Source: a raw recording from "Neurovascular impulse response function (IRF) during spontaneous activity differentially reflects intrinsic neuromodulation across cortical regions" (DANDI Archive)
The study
The authors use widefield imaging of dorsal cortex in awake, head-fixed mice to ask whether the coupling between spontaneous neuronal activity and haemodynamics depends on neuromodulators (norepinephrine, acetylcholine). Pupil, whisking and body movement track arousal.

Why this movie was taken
It is one of many resting-state recordings, and a control: this female C57BL/6 mouse carries a mutant GRAB-NE sensor designed not to respond to norepinephrine. Nobody chose it for its content. No stimulus is given. Left panel: mutant GRAB-NE fluorescence, corrected by the authors for haemoglobin absorption (vessel artefacts can remain). Right panel: total haemoglobin (blood volume) from reflectance; dilating vessels brighten. Both show the same field, two cranial windows, anterior up (possibly rotated or mirrored), masked in black outside. Each pixel's clip median is subtracted, so grey means near median, not absolute level. Range: GRAB -3 to +3% dF/F; haemoglobin -2.6 to +3.5 uM. The clip lasts 54 s, about 0.3 s per frame, every other frame interpolated. Pupil (2 s means): 30% of eye diameter at the start, 36% at 4-8 s, 27-28% near the end (recording median 34). No motion or bleaching correction by the preparers; smoothed; calcium not shown; single cells unresolved; no spatial scale.

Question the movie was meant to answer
How do mutant-sensor fluorescence and blood volume behave over time and across cortex at rest, and does either vary with arousal or movement?

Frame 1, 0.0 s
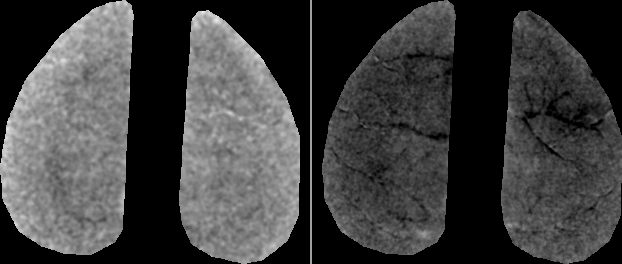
The dorsal cortex is fed by arteries that branch over its surface and dive into the tissue, supplying capillaries that drain to surface veins. Smooth muscle sets arterial calibre, and thus local blood volume, under the influence of neurons, astrocytes and neuromodulators. Norepinephrine, released widely by locus coeruleus axons, rises with arousal and can constrict vessels directly as well as change neuronal firing. Here cortical cells carry a GRAB-NE sensor mutated so that it should not report norepinephrine. Any fluorescence change that tracks arousal or blood would therefore point to something else, such as residual haemoglobin absorption, tissue autofluorescence or motion. The resting mouse lets us ask how both signals vary spontaneously.

At the start, the cortex holds about 1 µM less haemoglobin than its clip median across both hemispheres, and branching surface vessels show the deepest deficit. The trunks that run to the midline are probably veins draining toward the sagittal sinus, while finer blood-poor branches between them are probably constricted pial arterioles. The pupil, at 30%, is below its recording median, and whisking and body movement are near theirs, which suggests modest arousal. Mutant-sensor fluorescence is diffusely slightly above median, more so laterally. A thin bright line overlies one blood-poor vessel, as expected if less haemoglobin absorbs less light and the correction is incomplete. One frame cannot show whether the two signals are linked.

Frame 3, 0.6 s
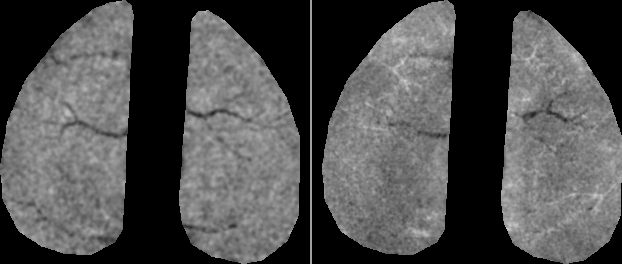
The cortex refills with blood in both hemispheres: within 0.6 s mean haemoglobin climbs by about 1.5 µM, from well below its median to above it. Fine branches in anterior and lateral cortex now exceed their medians, consistent with arterioles dilating as smooth muscle relaxes. Such a broad rise suggests a shared drive, perhaps arousal-related, though the pupil average is too coarse to time it. It is fast for vessels, so brain motion, or breathing and pulse sampled only every 0.6 s, may contribute.

Thicker trunks reaching the midline lag, still below median and below the surrounding tissue, which supports their identity as passively filled veins.

Mutant-sensor fluorescence falls slightly, most laterally, and dark lines appear along several trunks. This opposes the blood-volume change, as residual absorption predicts, but the dark trunks remain blood-poor, so total haemoglobin alone cannot explain them; less oxygenated blood left in the veins after the constricted phase, imperfect correction or motion could. Norepinephrine binding is not needed.

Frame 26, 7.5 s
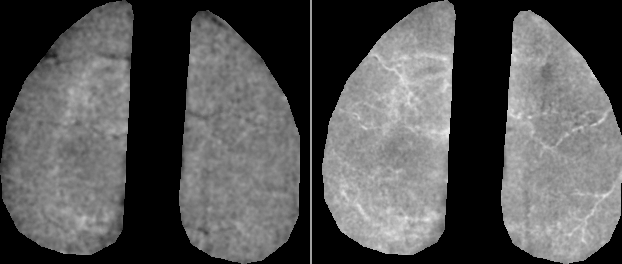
The cortical vessels go through about one cycle of dilation and constriction. Blood volume peaks in both hemispheres at 1.8 s, is mostly below median from 3.6 to 6.6 s with a small partial recovery near 5.4 s, and is high again by 7.5 s. Arteries seem to lead: a branch entering from the lateral edge fills by 1.8 s and is faintly blood-poor at 3.0 s, just as trunks reaching the midline fill. The trunks do not simply drain afterwards: they fall below surrounding tissue near 3.6 and 4.8 s and exceed it again at 6.0 s, so changes in venous pressure or movement may act on them too. Peaks about 6 s apart resemble vasomotion, though one cycle cannot establish a rhythm.

The pupil is widest at 4-8 s, whisking is above its recording median from 2 s, and body movement is modestly raised. This more aroused spell spans both trough and refilling. Norepinephrine may contribute to the constriction, but cannot be isolated here.

Mutant-sensor fluorescence does not simply mirror blood volume. It drops most at 1.2 s, before the blood peak, is back above median at the peak itself, rises during part of the trough and is low again near 7.2 s. Lateral cortex fits residual absorption best. A medial strip in one hemisphere is relatively bright at both blood peaks, so local overcorrection or metabolic autofluorescence may add to it.

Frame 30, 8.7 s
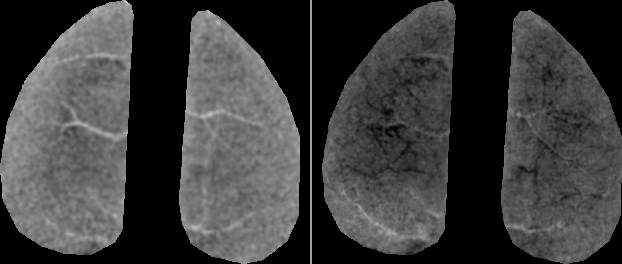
The arteries now constrict quickly and begin to empty the cortex. Blood volume is about 1.4 µM above median at 7.8 s, just below median at 8.4 s and clearly depleted by 8.7 s, a steeper fall than in the first cycle, so this is not a regular vasomotor rhythm. Laterally entering branches fade early. Fine branching vessels, probably pial arterioles, then become the most blood-poor structures, especially medially and centrally. Trunks reaching the midline stay above their surroundings, as slowly draining veins should, and posterior-lateral cortex of one hemisphere empties last. The constriction follows the wide-pupil period and starts as the pupil narrows slightly and whisking drops well below its recording median, so norepinephrine is a plausible but untested contributor.

Mutant-sensor fluorescence begins to rise laterally but stays low in the medial patches where blood is most depleted. Veins turn from dark to bright by 7.8 s, after the tissue began to fill, and stay bright while still relatively full. Simple residual absorption therefore fails locally: overcorrection fits the patches, and better-oxygenated blood reaching the veins after the dilation fits the trunks, with metabolic autofluorescence still possible in the patches.

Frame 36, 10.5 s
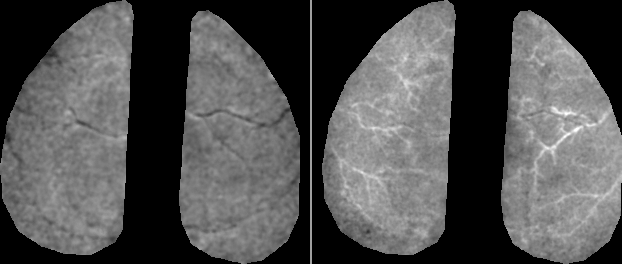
The cortical arteries first finish constricting, then dilate and refill the cortex. Blood volume is lowest near 9.0 s, starts recovering laterally and anteriorly by 9.9 s, and is above median almost everywhere by 10.5 s. Branches entering from the lateral edge then stand out most. Some follow courses that were blood-poor at 9.0 s, supporting their identity as actively resized arteries, probably middle cerebral branches. Midline trunks are most depleted relative to tissue near 9.6 s, as passively draining veins should be. This refilling follows the last by only about 3 s, so the fluctuation is irregular.

Mutant-sensor fluorescence stays high laterally during the trough and falls as blood returns. In the veins it does the opposite, turning dark at 9.6 s as they empty; less oxygenated blood leaving the constricted tissue would do this, as would overcorrection. A dim arc, clearest in one hemisphere and partly matched in the other, appears near 9.0-9.9 s without tracing a vessel. It overlies tissue that is more blood-depleted than cortex on either side of it and fades as that tissue refills, so local overcorrection of haemoglobin is the likeliest source.

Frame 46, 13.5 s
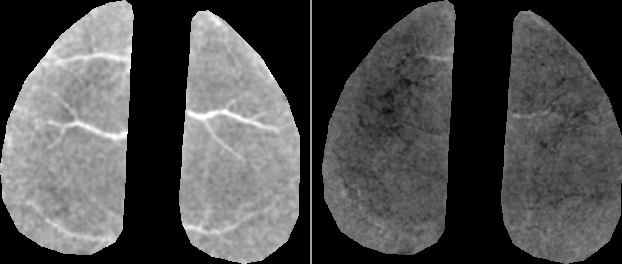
The cortical arteries constrict, and the cortex then refills once, briefly, and empties again more deeply. Laterally entering branches have faded by 11.4 s, just as midline trunks fill, repeating the artery-to-vein order. Blood volume falls below median at 12.0 s, rebounds at 12.6 s, then drops by 13.5 s. The rebound is diffuse, with weak arterial branches, so arterioles and capillaries within the tissue probably contribute. At 13.5 s fine anterior and medial branches are the most depleted, while some veins remain relatively full.

The accelerometer averages 4.3 mV over 12-14 s, more than twice its recording median, while the pupil changes little (32-33%). The second emptying therefore accompanies a bout of body movement, which could constrict vessels through arousal, change venous pressure or shift the brain; the coarse averages do not separate these.

Mutant-sensor fluorescence is bright in veins at 11.4 s as they fill, stays bright at 12.0 s, darkens at 12.6 s and brightens strongly by 13.5 s. Because this does not follow venous blood volume, simple overcorrection is inadequate there; changing venous oxygenation, arriving about half a second after each tissue filling, is a better candidate, though not shown here. Tissue fluorescence is again high at the trough but lower in the depleted medial patch.

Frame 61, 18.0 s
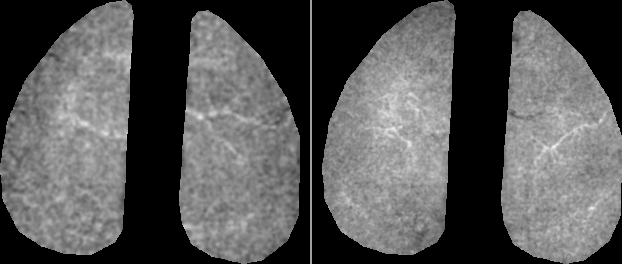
The cortex empties to its low point at 13.8 s, then refills first locally and later broadly. By 14.4 s, fine vessels in the anterior-central patch of one hemisphere, among the most depleted moments earlier, exceed their medians, with a weaker match in the other hemisphere. Posterior-lateral cortex remains blood-poor at 15.0 s, so these arterioles probably dilate in response to local neuronal activity, though calcium is not shown. The patch is still full at 16.2 s, but blood volume then falls everywhere to about 1 µM below median at 16.8 s; by 18.0 s most cortex is above median, and a laterally entering artery is full.

Midline veins are most depleted at 17.4 s, after tissue, as drainage predicts. However, their empty-full-faded sequence across 14.4-15.6 s is too quick for passive drainage alone. The accelerometer is raised throughout, to 3.8 mV at 16-18 s, so body movement probably contributes by squeezing the large veins or shifting the brain. In other head-fixed mice, large draining veins lose haemoglobin early in locomotion [PMC11931294].

Mutant-sensor fluorescence reaches its highest level so far at 13.8 s, about 1.2% above median, in the wake of the movement bout and with the blood trough. It is high again at 17.4 s. It falls laterally at 18.0 s but stays relatively bright in the blood-rich patch, as at 14.4 s. Local overcorrection or metabolic autofluorescence fits without norepinephrine binding.

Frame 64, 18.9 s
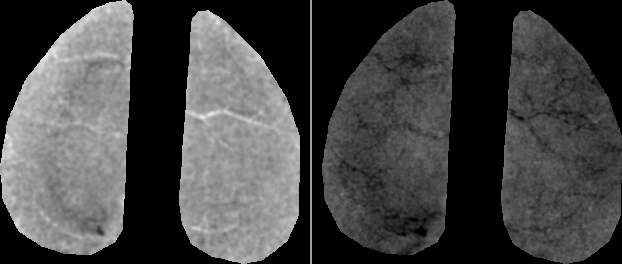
The cortical arteries constrict again, and blood volume falls from about 1 µM above its median to about 1 µM below it in under a second. The order differs from the 8.4 s emptying: a posterior-medial focus and then a posterior-lateral branch in one hemisphere deplete first, while central cortex fades later. The laterally entering artery in the other hemisphere loses its excess by 18.6 s, and fine networks are depleted in both by 18.9 s. A shared constrictor drive acting on local differences in arteriolar tone is plausible. The mouse is now quiet, with the pupil at 30%, whisking below its median and body movement at its median, so a new burst of movement is unlikely to explain the fall, although activity ended only shortly before.

Mutant-sensor fluorescence rises, most laterally, but less along a posterior arc that overlaps the most blood-depleted tissue. This strengthens a haemoglobin-linked explanation, such as local overcorrection, for the similar arc near 9.0-9.9 s. Both midline trunks are bright at 18.6 s, one more strongly, and both begin to fade as they become blood-poor by 18.9 s. The brightness follows the filling at 18.0 s with a short delay, as better-oxygenated blood draining from tissue would.

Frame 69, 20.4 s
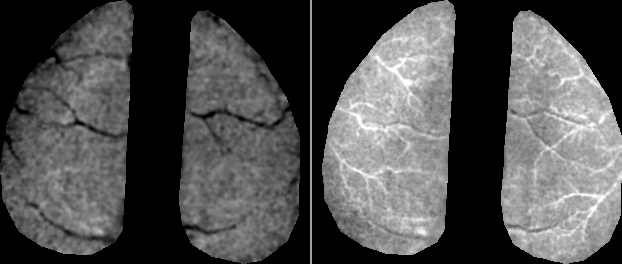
The cortical arteries finish constricting, then dilate strongly and refill both hemispheres. Blood volume is lowest near 19.2 s, about 1.7 µM below median, recovers laterally by 19.5-19.8 s, and arterial trees stand out by 20.4 s. The posterior-lateral branch that was depleted at 18.9 s is now overfilled, confirming active calibre change. Midline veins are still relatively blood-poor at 19.8-20.1 s, as delayed drainage predicts; one is filling by 20.4 s. The near-synchronous bilateral dilation suggests a shared drive. The pupil is at 30% with whisking and body movement near or below their medians, so this strong dilation does not need a bout of movement.

Around the trough, a curved tissue band in one hemisphere is blood-poor and dim in mutant-sensor fluorescence, and both deficits clear as arteries dilate. The band does not refill late: it swings in step with tissue on either side, only further, from about -2.3 to +2.0 µM. Its dimming is therefore best read as local overcorrection of a larger haemoglobin change. Whether it marks an arterial border zone, where distal middle cerebral branches meet neighbouring territories, is a guess.

Fluorescence falls as blood returns, again most laterally. The midline trunk that was bright while becoming blood-poor at 18.9 s is dark while blood-poor at 20.1 s, so blood volume alone cannot set its signal; changing venous oxygenation remains the better candidate.

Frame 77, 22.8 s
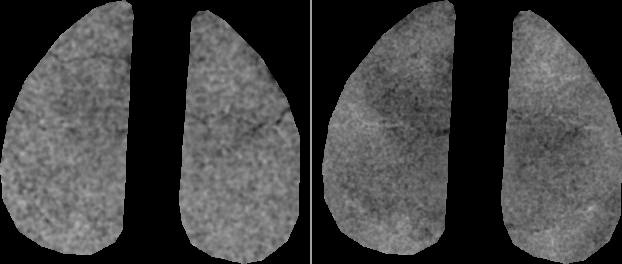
The cortical arteries constrict after their strong dilation, and their blood passes on through the tissue into the veins. Laterally entering branches stay full through 21.0 s and are faint by 21.6 s, while the midline trunks go from blood-poor at 20.4 s to filled at 21.0 s and keep a trace of blood until about 22.5 s. This is the clearest artery-to-vein sequence so far. Its lag, roughly half a second and limited by the 0.6 s sampling, is plausible for capillary transit.

Tissue then empties unevenly, after a small partial recovery at 22.2 s that spares the medial cortex of both hemispheres. By 22.8 s an anterior-central territory in one hemisphere and medial cortex in the other are most depleted, while tissue near a lateral artery stays fuller. The territory has a fairly sharp lateral border and few dark branches, suggesting regional loss from small vessels, perhaps under local neuronal control.

Mutant-sensor fluorescence stays low as blood first leaves, rises by about 1% at 22.2 s when some blood returns, and drops again as blood falls at 22.8 s, so it does not mirror blood volume here. The veins switch from dark to bright as they fill; fresher, more oxygenated blood arriving after the dilation could do this, and so could overcorrection.

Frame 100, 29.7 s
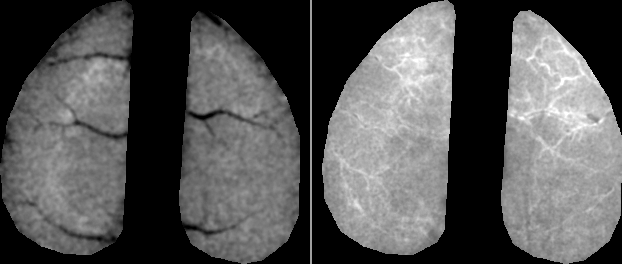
The cortical arteries dilate, constrict hard, then dilate again after a weak, partial recovery. At 24.0 s central and posterior-medial arteries are full beside blood-poor midline veins, separating the two vessel types clearly. By 25.2 s tissue is deeply depleted, most in anterior, lateral and posterior cortex of one hemisphere. Lateral tissue recovers first at 26.4 s. At 27.6 s central-medial cortex fills in both hemispheres while anterior cortex stays blood-poor, a matched regional dilation, and after a dip at 28.2 s both hemispheres refill by 29.7 s, with anterior branches fullest. The veins remain blood-poor from 24.0 to 28.5 s, consistent with slow venous refilling, so a short artery-to-vein lag is not general. Shared constrictor drive is plausible; the pupil stays small, at 29-31%, with only modest whisking and body movement, so strong arousal is not evident.

Venous mutant-sensor fluorescence is bright at 24.0 and 25.2 s, dark at 26.4 s and darkest at 29.4 s, just as tissue refills. The veins are blood-poor in both the bright and the dark states, so venous blood volume does not set the signal. Bright veins accompany or follow dilation and dark veins follow the long depletion, as venous oxygenation would predict. The tissue arc dims at 25.2 and 28.5 s and brightens with refilling. It fills in step with tissue beside it but by a larger amount, which suits local overcorrection.

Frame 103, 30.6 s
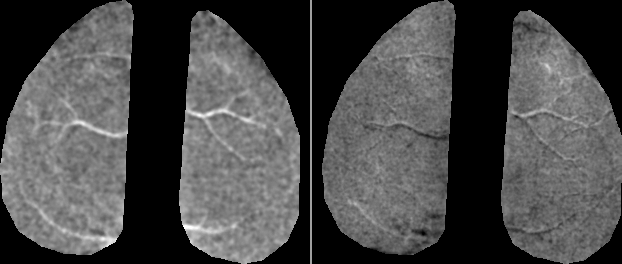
The cortical arteries complete their dilation, and the cortex then loses its extra blood within about 0.6 s. Blood volume peaks across both hemispheres at 30.0 s, about 1.9 µM above median, when midline veins also fill, and is back at its median by 30.6 s. Shared arterial constriction is plausible, but the brain probably also shifts. At 30.6 s, midline trunks in one hemisphere carry a blood-rich edge beside a blood-poor edge, as sideways displacement would produce, and body movement averages 4.2 mV over 30-32 s, more than twice its recording median. Sub-second changes in vessel contrast may therefore include movement as well as calibre change. The pupil is not enlarged, at 29%.

Mutant-sensor fluorescence is lowest laterally at the blood peak and recovers as blood falls. Veins turn from dark to bright within 0.6-1.2 s of the tissue filling, so fresher blood draining into them fits, with motion a further candidate. The curved tissue band is bright while overlapping a blood-rich band at 30.0-30.3 s, then fades as it empties. It empties in step with neighbouring tissue, so this supports local overcorrection rather than delayed flow, without norepinephrine binding.

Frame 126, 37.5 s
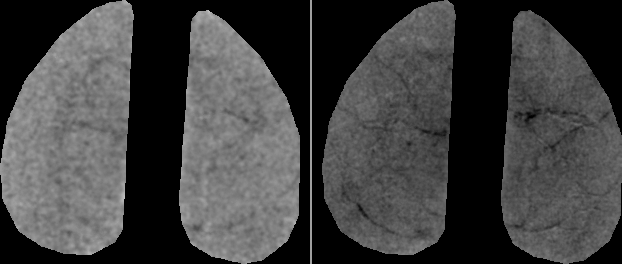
The cortical vessels empty, refill weakly and empty again. Blood volume reaches about 1 µM below median at 32.4 s, with the anterior-central territory of one hemisphere most depleted. Lateral and anterior tissue recovers first, leaving medial cortex and midline veins blood-poor at 33.0 s, as expected if arterial supply returns laterally and drainage lags. The recovery at 33.6 s only slightly exceeds the median. At 34.2 s the veins are full while a laterally entering artery in the other hemisphere is already blood-poor, so constriction has probably begun upstream. The veins are depleted again by 35.4 s, too fast for passive drainage alone, so motion or venous pressure may contribute. At 37.2 s blood volume falls to about 1 µM below median once more, with fine arterial branches the darkest structures, before it starts to recover. Body movement subsides to its resting level and the pupil narrows to 28%, so the later constriction occurs in a quiet mouse.

Mutant-sensor fluorescence no longer mirrors tissue blood volume. It is highest at 31.2 s, during the movement bout, falls while the cortex is still emptying, and is lowest at 36.0 s with blood near median. The depleted anterior-central tissue, the blood-poor artery and, by 37.5 s, the blood-poor midline trunks are dim. Local overcorrection fits the tissue patch, without requiring norepinephrine binding.

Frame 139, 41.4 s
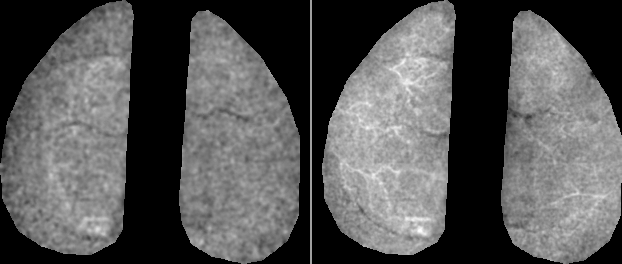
The cortical arteries begin to dilate, fall back, then dilate strongly, more in one hemisphere. Anterior branches in both hemispheres fill by 38.4 s while midline veins stay blood-poor, but blood volume drops again by 39.6 s. Lateral tissue then recovers while a central-medial territory stays depleted through 40.8 s, matched in the two hemispheres, suggesting regional arteriolar tone. By 41.4 s one hemisphere's arterial trees stand out from anterior to posterior and its blood is 1.3 µM above median; the other's lag, at about 0.9 µM, so dilation here is not simply a uniform shared drive. The mouse is quiet, with the pupil at 28-29% and only slightly raised body movement.

Mutant-sensor fluorescence stays near its median through 39.6 s, then drops by about 1% almost everywhere at 40.2-40.8 s while blood volume is only slightly below median, and returns to median as blood surges at 41.4 s. No simple function of local blood volume gives this sequence. Oxygenation or metabolic autofluorescence may contribute, and ragged depletion at the posterior edge at 39.6 s leaves movement possible. Norepinephrine binding should not explain it. The medial arc brightens with refilling, again consistent with local overcorrection.

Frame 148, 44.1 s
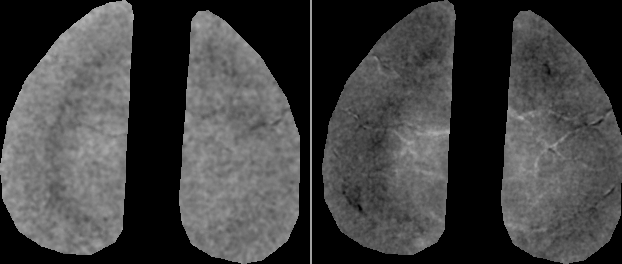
The cortical arteries give up their broad dilation and hold blood only in a central-medial territory, closely matched in the two hemispheres. Laterally entering branches fade after 42.0 s, while central-medial branches stay full until 43.2 s as anterior and lateral tissue empties. That contrast persists, weaker, at 44.1 s, so constriction is regional. The accelerometer averages 4.3 mV over 42-44 s and the pupil widens from 29 to 32%, so the mouse moves while this territory keeps its supply. Matched limb sensorimotor activity could sustain it: in other head-fixed mice, locomotion raises blood volume in the forelimb and hindlimb area but little or not at all in frontal cortex [PMC6893036]. Calcium is not shown, and the territory is not mapped here.

The midline veins match their surroundings at 42.0 s, are strikingly depleted along whole trees at 42.6 s, and recover by 43.2 s. This is too fast for passive drainage; compression or pressure changes during the body movement, or an oxygenation error, fit better. In other mice the large draining veins lose haemoglobin early in locomotion, before cortical blood volume rises [PMC11931294].

Venous mutant-sensor fluorescence is bright at 42.0 s and in the depleted state, so venous blood volume alone cannot set it; the brightening follows the tissue filling of 41.4-42.0 s. By 44.1 s, tissue fluorescence is highest laterally, with a dim arc overlapping depleted tissue, again suggesting local overcorrection.

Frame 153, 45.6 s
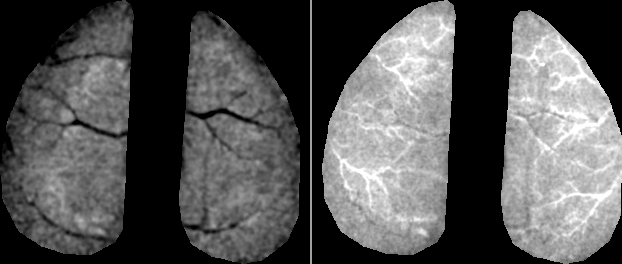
The cortical arteries first let the central-medial blood supply fade, then dilate together in both hemispheres. At 44.4 s the medial branches dim and lateral cortex empties further. Blood volume recovers to about its median by 45.0 s, and by 45.6 s arterial trees are strongly filled from anterior to posterior. The laterally entering artery switches from depleted to overfilled, confirming active calibre change. Unlike at 41.4 s, both hemispheres take part almost equally, so a shared dilator drive is plausible. The dilation follows the movement bout of 42-44 s, while body movement is still raised and the pupil is narrowing to 29%, so a delayed response to movement is possible but one event cannot show it.

Venous mutant-sensor fluorescence starts to dim at 44.4 s and is deeply dark by 45.0 s, when tissue is only back at its median and before the arteries fill, so the new filling cannot be the cause. Less oxygenated blood draining after the 43.8-44.4 s depletion fits better. Blood-rich and blood-poor segments along the trunks at 45.0-45.6 s may reflect arteries running beside them as much as movement.

Tissue fluorescence then falls, most at the lateral and anterior margins, restoring an inverse relation there. The arc switches from dim to relatively bright as it refills, again favouring local overcorrection over norepinephrine binding.

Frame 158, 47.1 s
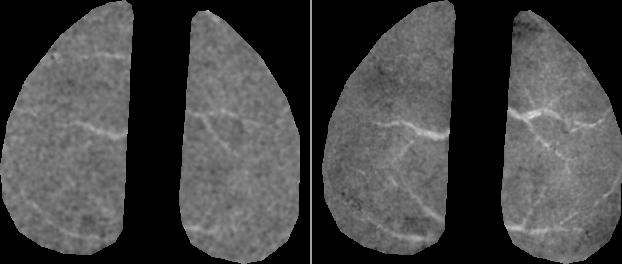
The cortical arteries hand their blood on to the veins, then constrict. Arterial trees are full at 45.6-45.9 s and fade from 46.2 to 46.8 s. The midline trunks and their oblique tributaries switch from partly blood-poor to filled by 46.2 s, when total blood volume peaks at about 2.6 µM above median, the largest surge so far, and stand out most at 46.8 s as tissue empties. By 47.1 s tissue is back to about its median, and below it in the anterior-lateral cortex of one hemisphere. The same order in both hemispheres, with a lag of roughly half a second, supports capillary transit, though so quick a filling may include movement. The surge follows raised body movement at 42-46 s, but the pupil is only 28-29% and the mouse is still by 46-48 s, so strong arousal is not evident.

Mutant-sensor fluorescence in the trunks is dark at 45.6 s, neutral at the blood peak and bright only by 46.8 s. This delay fits more oxygenated blood reaching the veins after the dilation better than overcorrection of blood volume alone. Lateral tissue recovers as blood leaves, and the bright arc fades with the hyperaemia, again without needing norepinephrine binding.

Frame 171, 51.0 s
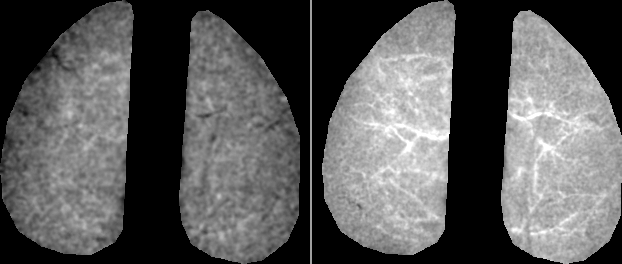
The cortex refills in two stages: first around a central-medial territory, then through it. Blood volume dips to its low point near 47.4 s and partly recovers to about 1 µM above median at 48.6 s, led by lateral and anterior cortex. At 49.2-49.8 s the central-medial territory holds less blood than its surroundings, more clearly in one hemisphere. The same region kept its blood at 43-44 s while its surroundings emptied, so its arterioles probably follow local demand, perhaps matched sensorimotor activity, as well as any shared drive. The mouse moves at 42-44 s but is still at 46-50 s, which fits, though calcium is not shown. By 51.0 s the territory fills most of all, and branching vessels within it, probably dilated arterioles, stand out in both hemispheres. The pupil is small, at 27-28%, but whisking rises to its highest average of the recording so far at 50-52 s.

The midline veins are full at 49.8 s, blood-poor at 50.4 s and full at 51.0 s, too fast for passive drainage; movement, venous pressure or an oxygenation error probably contributes.

Mutant-sensor fluorescence falls across the whole cortex to its lowest level so far at 49.2-49.8 s, about 1.3% below median, while the mouse is still, and then recovers although the blood peak of 51.0 s is larger. Blood volume alone does not set it. Venous fluorescence is dark by 48.0 s while the veins hold their blood, about half a second after the tissue trough, as less oxygenated drainage would predict.

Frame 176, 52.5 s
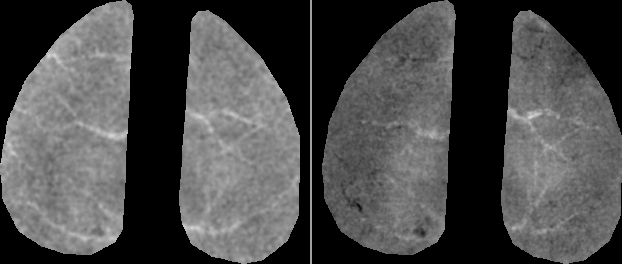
The cortical arteries constrict after their surge, and blood clears the fine branches and lateral tissue before it clears the veins. Branching vessels are fullest at 51.0-51.3 s. The midline trunks thicken to a peak near 51.6 s as lateral tissue already fades, then weaken by 52.5 s. This repeats the hyperaemia-to-drainage order of 45.6-47.1 s, with a similar sub-second lag. By 52.5 s, fine anterior and posterior-lateral branches are blood-poor, probably constricted arterioles, while the central-medial territory keeps more blood in both hemispheres, as at 43-44 s. Local demand probably delays constriction there. The pupil stays small, at 28%, which argues against strong arousal, but whisking at 50-52 s is well above its recording median and body movement is rising, so a behavioural contribution cannot be excluded.

Mutant-sensor fluorescence rises broadly as blood leaves, again without needing norepinephrine binding. Trunks already full but indistinct at 51.0 s become bright by 51.6 s and stay bright as they drain. This recurring delay supports better-oxygenated venous blood arriving after dilation, though oxygenation is not shown separately and movement remains possible.

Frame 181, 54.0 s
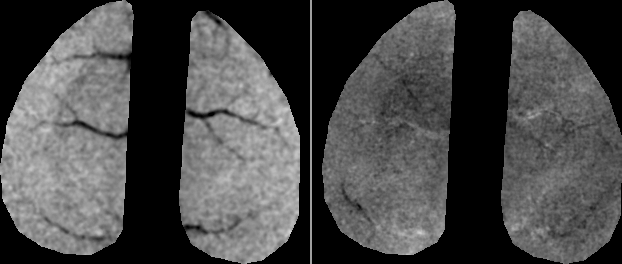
The cortical arteries complete their constriction, then blood begins to return while the veins change state. Blood volume is lowest from about 52.8 to 53.4 s, most in anterior-medial cortex of one hemisphere. By 54.0 s lateral, anterior and posterior tissue has partly recovered, but an anterior-central patch stays depleted, probably because its arterioles relax later. The midline trunks lose their fill between 52.2 and 52.8 s, and one shows blood-rich and blood-poor segments side by side. Body movement averages 3.4 mV from 52 s, nearly twice its recording median, so movement probably contributes.

Venous mutant-sensor fluorescence fades from bright and turns deeply dark along whole trees by 54.0 s, although these veins hold slightly more blood than the tissue around them. Blood volume alone cannot explain this. More deoxygenated blood draining after constriction could, complementing the brightening after dilation, though oxygenation is not shown.

The tissue arc dims over depleted cortex, as before, but tissue fluorescence then rises as blood returns, again breaking the inverse relation. This sensor should not report norepinephrine, so its fluctuations caution against reading similar signals as neuromodulator release. They may still accompany movement, through blood, oxygenation or displacement of the brain.

